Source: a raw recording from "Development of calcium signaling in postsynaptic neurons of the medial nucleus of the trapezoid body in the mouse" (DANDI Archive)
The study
The authors image calcium in MNTB neurons in brainstem slices from mice aged one day to three weeks, spanning hearing onset at about day 12, while giving transmitter receptor agonists or trains of electrical stimuli.

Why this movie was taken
It is one of many recordings made to compare receptors and ages. Here AMPA, an agonist of AMPA-type glutamate receptors, was applied to a slice from a female at postnatal day 21. Application time and dose are not stored. Left: widefield GCaMP fluorescence (brighter when calcium rises), fixed contrast, not corrected for bleaching. Right: dF/F against each pixel's first 40 s, with a rough linear bleaching correction using the last 40 s; dark grey is no change, black -5.9%, white +17.7%. Background was not subtracted and motion not corrected: paired light and dark edges suggest tissue movement, slowly darkening cells may be bleaching, and horizontal bands or uniform shifts may be optical. 100 frames, 0 to 594.3 s, about 6 s apart (every second raw frame), pixels binned 4x4. Scale not recorded; orientation may be rotated or mirrored. Not selected for content, so it may be uneventful.

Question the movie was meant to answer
Does fluorescence in MNTB cells of this age change during a recording with AMPA application and, if so, when, in which cells, and can it be told from movement, bleaching or optical shifts?

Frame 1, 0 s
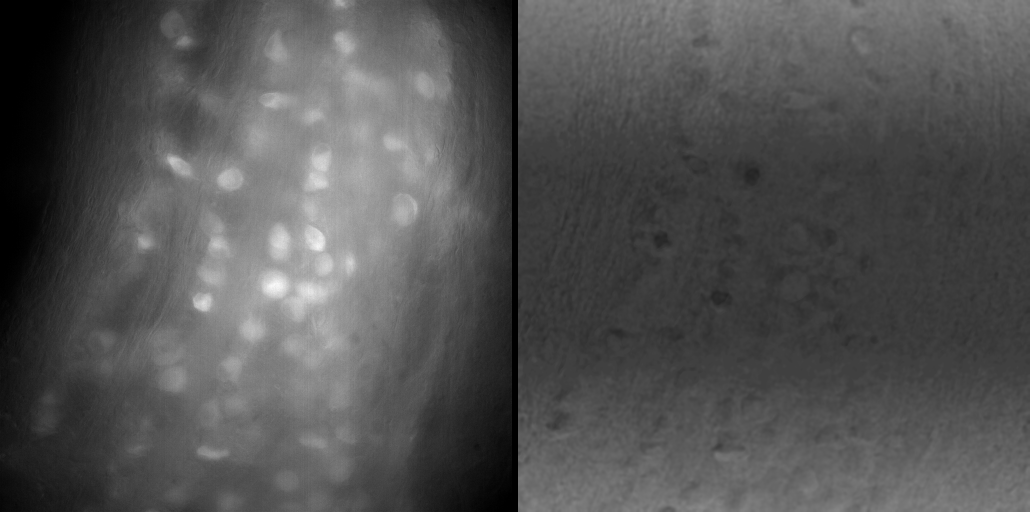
The principal neurons of the MNTB rest here as compact round or oval somata among fibres that probably include trapezoid body axons, seen as fine parallel striations. Each principal neuron normally receives one calyx of Held, whose glutamate opens AMPA receptors and triggers a precisely timed spike, which the neuron converts into glycinergic inhibition of other auditory nuclei. By P21, past hearing onset, work elsewhere shows fast GluA4-dominated receptors with little GluA2 [PMC6961283], strong potassium currents that limit firing, and substantial calcium buffering. Applied AMPA bypasses the calyx: it should depolarise the neurons, admitting calcium through voltage-gated channels and perhaps directly through GluA2-poor receptors. Desensitisation and buffering could keep the response small.

GCaMP already differs widely between somata, which could reflect expression, depth or resting calcium; some cells show a paler centre, suggesting indicator kept out of the nucleus. In dF/F most cells merge with their surroundings, so no population-wide response is under way. Three bright somata sit slightly below their own first-40-s mean, perhaps because their calcium was about to rise, though a faint pale edge beside two of them also allows small movement or imperfect bleaching correction. The broad pale bands above and below cross cells and neuropil alike, so they are probably optical.

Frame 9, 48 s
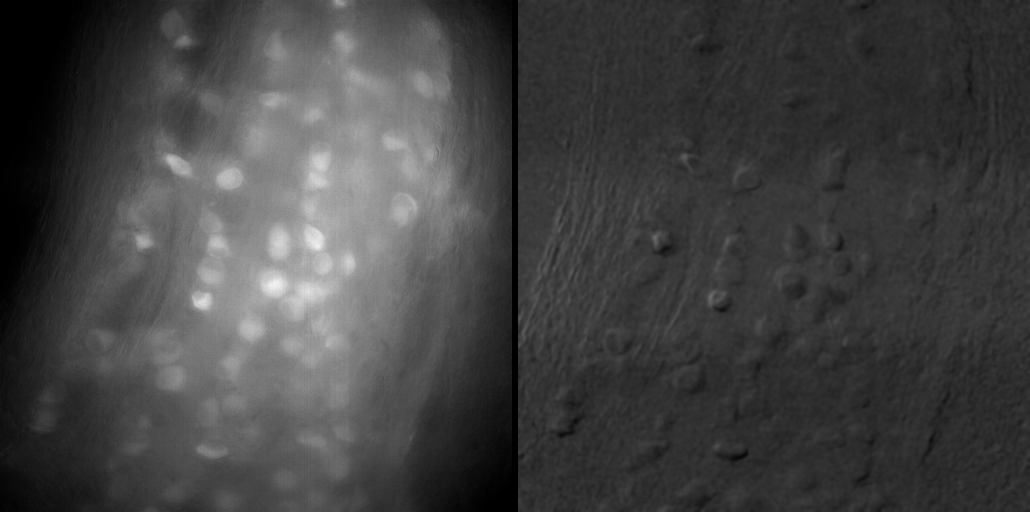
The slice tissue has begun to shift, and the neurons show no clear population-wide calcium response to AMPA. Around 24 s the somata were nearly indistinguishable from their baseline. From 30 s, and strongly by 42 to 48 s, many somata gained a pale rim on one side and a dark rim on the other, oriented alike across the nucleus. The fibres beside them show the same relief, which postsynaptic calcium entry would not produce. The tissue therefore probably moved slightly toward its fibre-rich flank, perhaps through changed perfusion or relaxation of the slice; swelling after agonist is possible, but the application time is unknown.

Two of the three somata that began below baseline now have paler interiors as well as dark edges, so a small calcium rise there remains possible, though displacement of unevenly filled cells could do the same. The central cluster looks slightly darker, with no sign of calcium gain. The broad bands come and go between neighbouring frames, supporting an optical origin.

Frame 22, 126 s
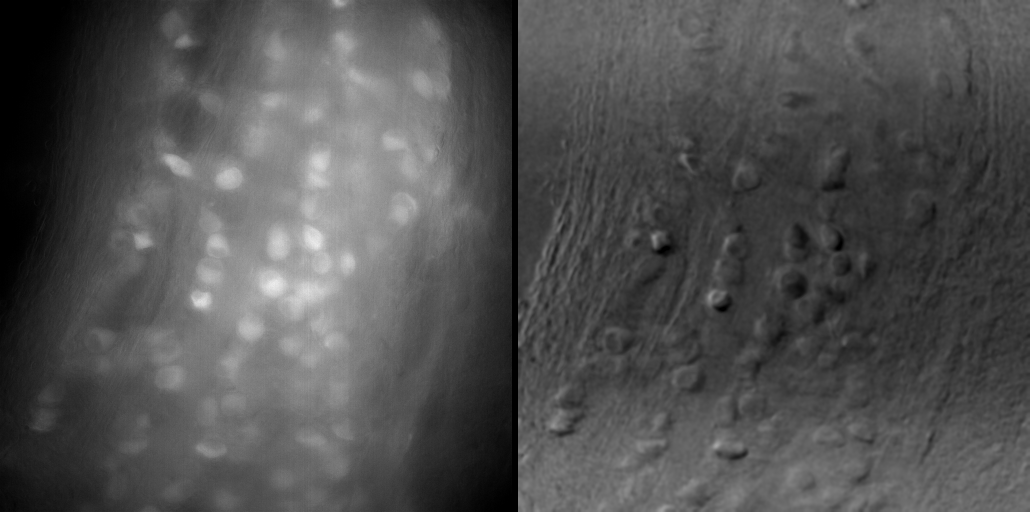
The MNTB neurons still show no concerted calcium rise that would mark AMPA-driven depolarisation; the slice keeps shifting. The one-sided relief deepened on somata and fibres together until about 102 to 114 s, then eased by 126 s across the whole nucleus and the fibres on both flanks, so the tissue as a whole has settled part of the way back.

The central neurons became darker than the neuropil around them and remain so. Falling calcium could do this, but bleaching of strongly labelled cells or a focus change is at least as likely. Several dim somata at the opposite, lower end of the nucleus instead gained paler interiors from about 72 to 84 s, still faintly visible at 114 s when the broad pale bands had vanished. A weak calcium rise in these cells is possible, but their slow, graded change alongside darkening elsewhere also fits a slight tilt bringing them into focus. If AMPA has arrived, any response is too small to separate from movement here.

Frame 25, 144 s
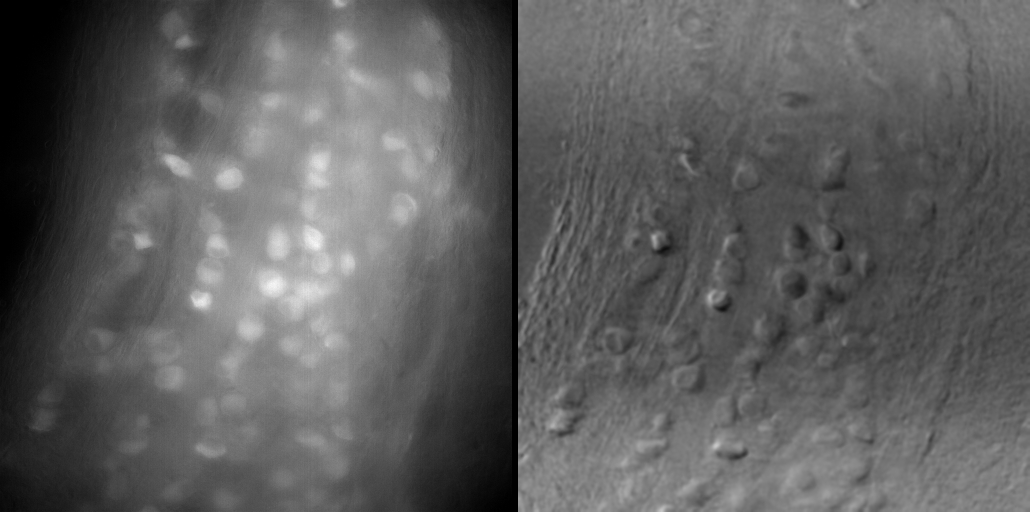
The MNTB neurons show no detectable calcium response over these 18 s. A small lift in dF/F by 138 to 144 s spans somata, neuropil and the fibre-rich flank alike, so it probably reflects illumination or out-of-focus light rather than calcium entering AMPA-depolarised neurons, which should brighten against their surroundings.

The slice seems to have paused in its displaced position: somata and fibres keep the same one-sided relief, with little further recovery, so the settling back suggested at 126 s has not clearly continued. The central neurons stay darker than the neuropil by about the same amount, and the lower somata keep their faint pale interiors. Such steady offsets fit a lasting change in position or focus better than a calcium transient, though a small sustained calcium change cannot be excluded. Either AMPA has not yet arrived, or desensitisation, buffering and extrusion keep any response below what this recording resolves; brief transients could also fall between frames.

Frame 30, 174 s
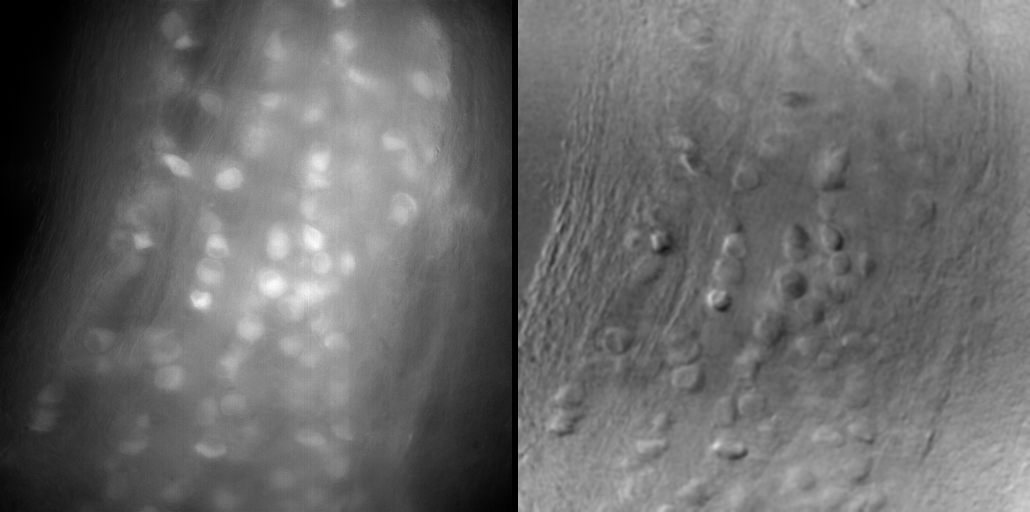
Scattered MNTB neurons raise calcium slightly and almost together at 168 s, the first cell-specific response in this recording. Within one 6 s step about 18 somata brighten by roughly 0.6 to 1.7% against their surroundings, in the upper nucleus, the short column, the central cluster, just below it and the lower nucleus; none gained as much in any step of the preceding 30 s. They fill from within while the one-sided rims and fibre relief stay unchanged, so movement, focus or a uniform light shift explains this poorly. By 174 s most hold the gain and a couple already fade.

AMPA reaching the tissue is the likely trigger, with weak depolarisation opening voltage-gated calcium channels. The application time is not stored, but in three other AMPA recordings of this study somata brightened abruptly between about 150 and 174 s, and in a DHPG recording from the same mouse none did. The small size suggests strong potassium conductance, buffering or little drug so far.

The largest change is less specific: from about 162 s the fibre tract beyond the central cluster brightens smoothly across fibres and neuropil, without outlining cells, as stray or out-of-focus light would. Most central neurons remain darker than their surroundings, so the response is patchy.

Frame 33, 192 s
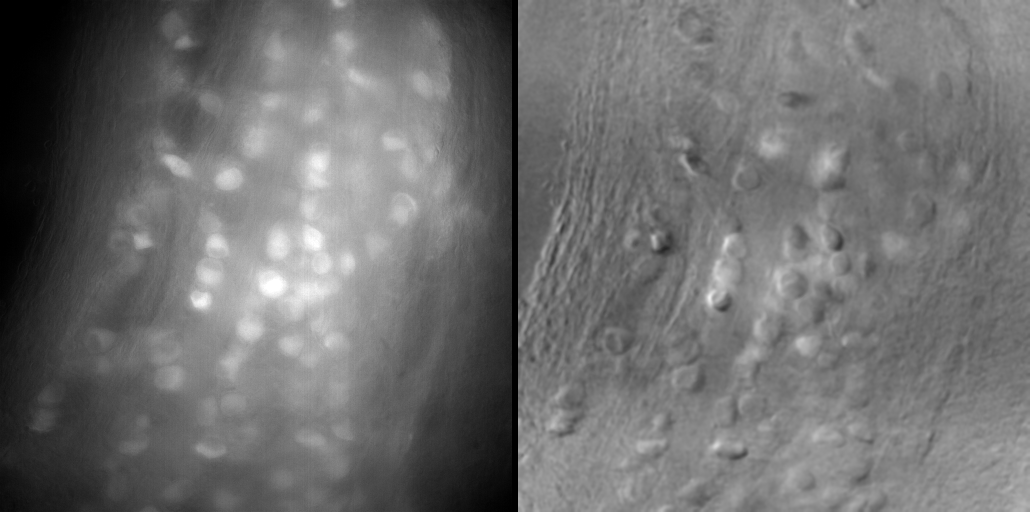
A subset of MNTB neurons now raises calcium far more than in the first small step at 168 s. Some of the cells that stepped then slip back by 180 s; from 186 s somata begin to climb and several stand 3 to 4% above their surroundings, relative to baseline, by 192 s: two in the upper nucleus, the middle of the short column, one just below the central cluster, and blurred, probably deeper cells on the side away from the fibre-rich flank. They fill from within while the one-sided rims and fibre relief stay almost unchanged, so movement, bleaching or a uniform light shift explains this poorly. The large central neuron also loses much of its darkness, although its neighbours lag.

AMPA reaching the tissue is the likely trigger, depolarising the cells and opening voltage-gated calcium channels, perhaps with some entry through GluA2-poor receptors. A small near-synchronous step followed by a staggered, patchy climb could reflect a rising drug concentration acting on cells that differ in health, receptor drive, potassium conductance or buffering. The faint haze between responders could be neuropil calcium or light from deeper somata.

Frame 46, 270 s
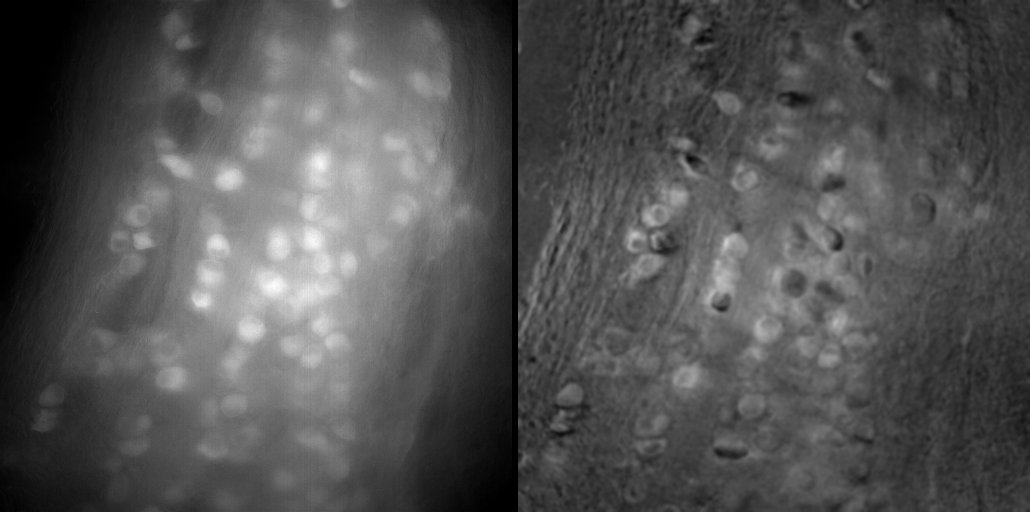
The calcium response spreads through more MNTB neurons, then wanes in the earliest responders. Somata in and below the central cluster peak around 204 to 216 s, and the large central neuron briefly rises above baseline. Several then fade from about 222 s, and that neuron is dark again by 246 s, while the short column declines more slowly. Calcium extrusion and uptake, receptor desensitisation, calcium-channel inactivation or falling AMPA could each end the rise.

A group beside the fibre-rich flank follows later, with a soma in the upper nucleus and some in the lower nucleus: the flank cells start by about 204 s, reach most of their gain by 240 s and still hold it at 270 s. Their bright cytoplasm around darker centres fits indicator largely excluded from the nucleus. The slice slid sideways from 216 to 240 s and sprang most of the way back by 246 s, yet these cells brightened smoothly through both moves, so sideways movement does not explain them. Calcium entering late, through slower drug penetration or weaker drive, is the likelier cause, though a slow depth change on that flank may add to it. The broad darkening by 270 s includes fibres and neuropil, so it is probably optical rather than falling neuronal calcium.

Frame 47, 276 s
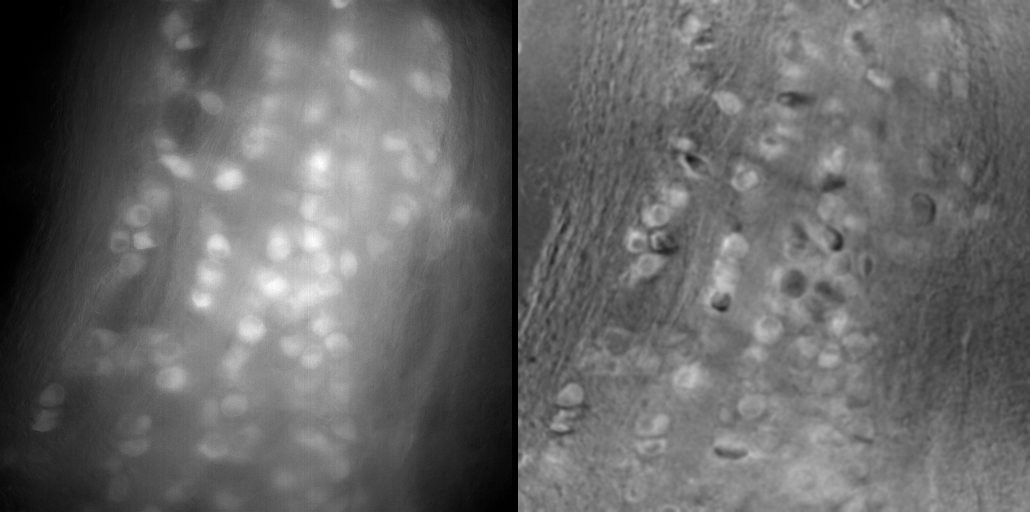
The MNTB neurons hold the calcium state they had at 270 s, with no new response and no clear further decay. Almost everything brightens in dF/F, most strongly toward both the upper and lower ends of the field and least through the middle, and somata, fibres, neuropil and the nearly cell-free margin lift together while the cells barely change against their surroundings. A broad shift that reverses within one 6 s step is probably optical, which supports that reading of the darkening at 270 s.

The group beside the fibre-rich flank keeps its pale cytoplasm around darker centres, the short column stays pale, and the large central neuron stays dark. GCaMP generally releases calcium within about a second, so if the persistent paleness is calcium, entry must still be offsetting extrusion and uptake, perhaps through lingering AMPA-driven depolarisation. The tissue now lies within a small fraction of a soma of its starting position, so sideways displacement contributes little to these cells; a depth offset, which alignment in the image plane cannot reveal, could still sustain part of the pattern.

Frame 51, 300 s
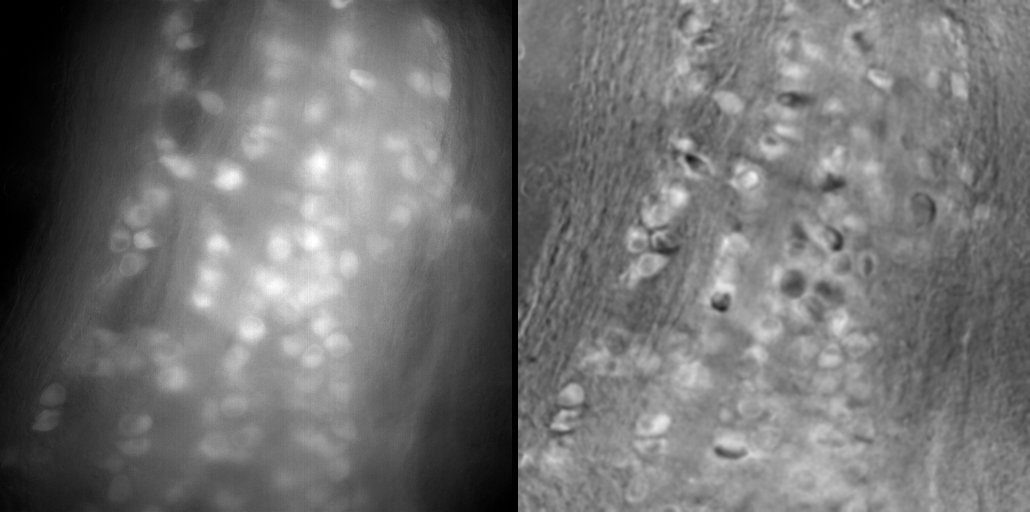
The MNTB neurons diverge further. Cells in the group beside the fibre-rich flank become paler, as do the lower pair near that flank, a soma in the upper nucleus and one between that soma and the flank. Meanwhile the top of the short column and the rounded soma below the central cluster lose contrast with their surroundings. The gains build gradually over about 24 s, whereas the earlier optical shifts reversed within one step. They could therefore reflect continuing calcium entry in later responders while earlier ones clear calcium.

Focus is a serious alternative, and it is now clearly changing. Several lower somata blur as the brightening pair sharpens, fibres on both flanks lose the fine pattern they had at the start, and fibres along the opposite margin gain relief, although the tissue barely moves sideways. The slice is therefore probably tilting or drifting in depth, which would make cells gain or lose signal without any calcium change. The large central neuron and its neighbours stay dark, so the response there has not returned. The cells that filled from within before this refocusing, including the flank cells that had paled by 246 s, remain the more convincing AMPA responders; gains added since then are weaker evidence.

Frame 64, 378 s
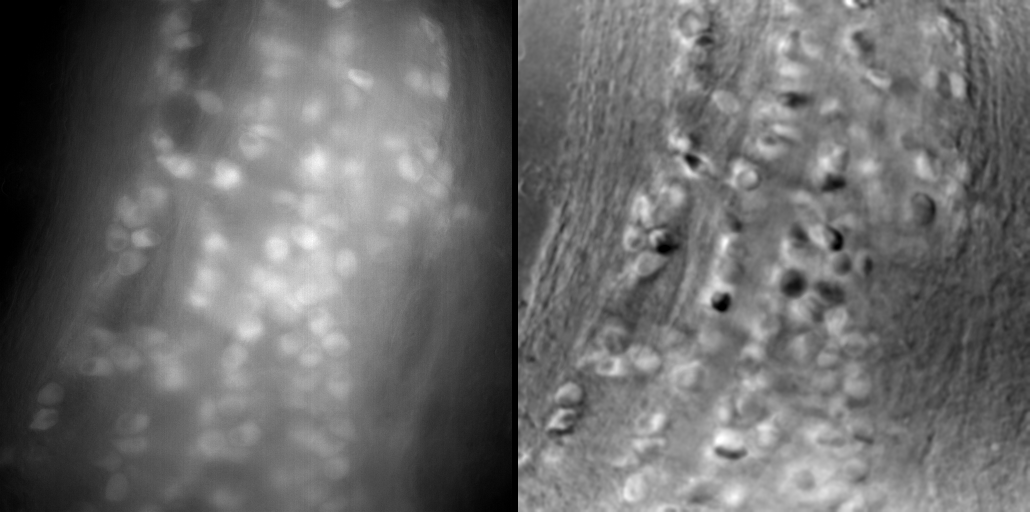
The slice now moves more than its neurons visibly signal. The one-sided relief deepens steadily from about 324 to 366 s, on somata and on fibres along both margins, then eases by about a third by 378 s as the tissue slides part of the way back. Lower somata emerge with clearer outlines and dark centres, and a rounded dark profile in the upper nucleus, perhaps a vessel or unlabelled cell, becomes better defined. Together these point to sideways drift plus a change in depth, probably from slow relaxation or swelling of the tissue.

The late responders with pale cytoplasm, the lower pair and the upper soma all lose paleness from about 324 s. Calcium extrusion and mitochondrial uptake could be returning them to rest, but their edges change too, which weakens the case for continuing calcium entry made at 300 s. New pale interiors in the lower nucleus come with this refocusing, so they are not clear AMPA responses. The central neurons darken further, where bleaching and displacement are likelier than calcium falling below rest.

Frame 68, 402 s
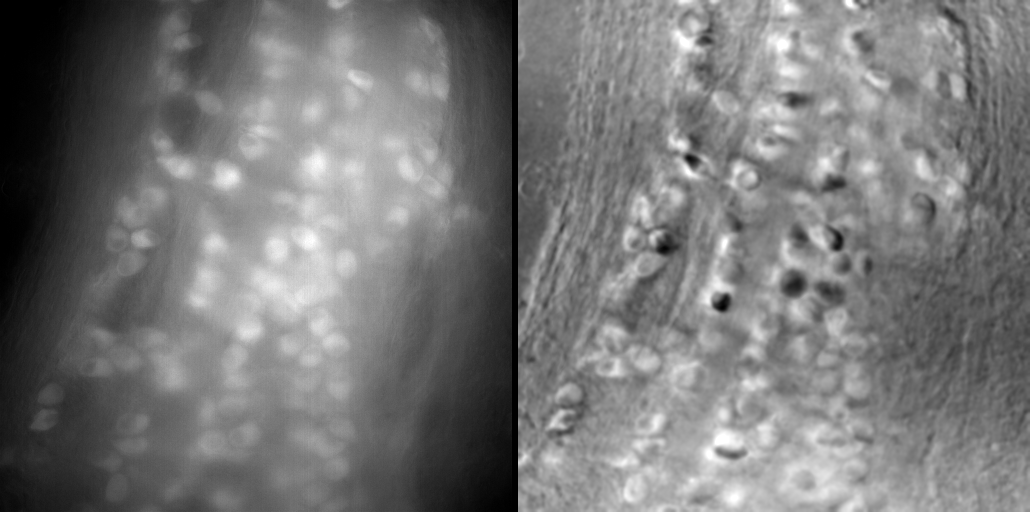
A few scattered MNTB neurons brighten late, while the nucleus as a whole shows no renewed AMPA-driven calcium rise. A soma on the fibre-rich flank, below the late responders, had been flat until about 372 s; it climbs step by step to about 4% above that level by 402 s, its dark profile giving way to pale cytoplasm. A soma on the opposite margin and one low on the flank gain about 2% on the same time scale. Their neighbours barely change, and the fibres keep their sharpness, so a broad refocusing explains this poorly. A small late calcium rise in a few cells is the likelier reading, perhaps from slow drug penetration, spontaneous activity or failing calcium control in injured cells, though a local movement in depth cannot be excluded.

The slice wavers sideways but ends near its position at 378 s. Most other somata and the fibres along both margins keep their relief, and the central neurons stay dark, as displacement, bleaching or focus would leave them. The brightening toward both ends of the field at 402 s includes neuropil and is probably optical. Whether AMPA is still present cannot be judged.

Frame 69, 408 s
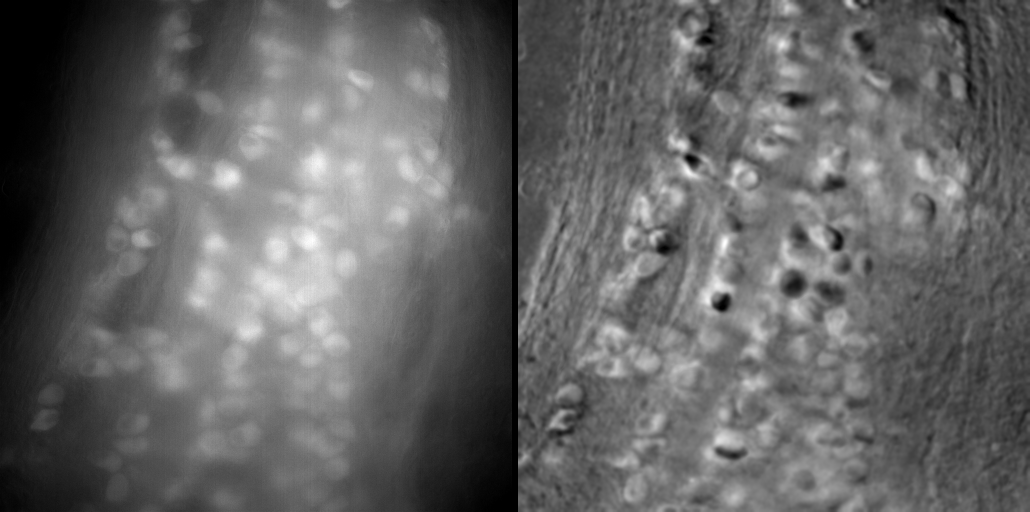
Most MNTB neurons show no new calcium response over this 6 s step, and none of them visibly clears calcium; the soma on the fibre-rich flank that had begun to brighten gains slightly more against its neighbours. Both ends of the field darken in dF/F while the middle hardly changes, but somata, neuropil and the fibre tracts on both sides fall together there, and pale and dark cells alike keep nearly the same contrast against their surroundings. Calcium extrusion after AMPA-driven entry should instead dim the responding somata relative to the tissue around them. This drop undoes the brightening at 402 s, which supports its optical origin.

The slice also holds its position, with the one-sided relief on somata and fibres unchanged. The central neurons stay dark, and the late responders near the fibre-rich flank keep their weak pale cytoplasm, so any calcium difference remaining in them is steady and still inseparable from displacement, focus or bleaching.

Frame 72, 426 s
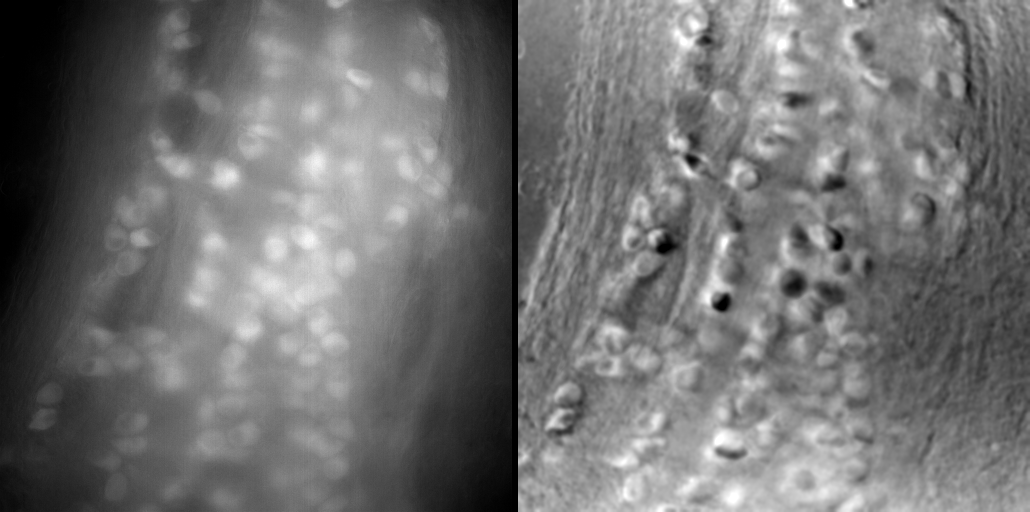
The few MNTB neurons that brightened late hold their calcium signal rather than being joined by others. The soma on the fibre-rich flank levels off at about 414 s, roughly 5% above its level before the rise, and stays near there at 426 s; the soma on the opposite margin reaches a similar plateau, about 3% up. A steady plateau in isolated cells, against neighbours that do not brighten, fits sustained calcium entry balanced by extrusion and uptake.

A few other cells along both margins lose some paleness: the late responders near the fibre-rich flank dim slightly by 420 to 426 s. Slow clearance could be bringing them toward rest. However, the slice slides a further third of its displacement sideways over these frames, deepening dark rims such as that of a soma just below the late responders, so drift is at least as likely. The central neurons stay dark, with almost the same contrast against the neuropil.

The strong lift at both ends of the field at 426 s appears within one step and includes fibres and nearly cell-free tissue while sparing the middle, so it is probably optical rather than neurons taking up calcium.

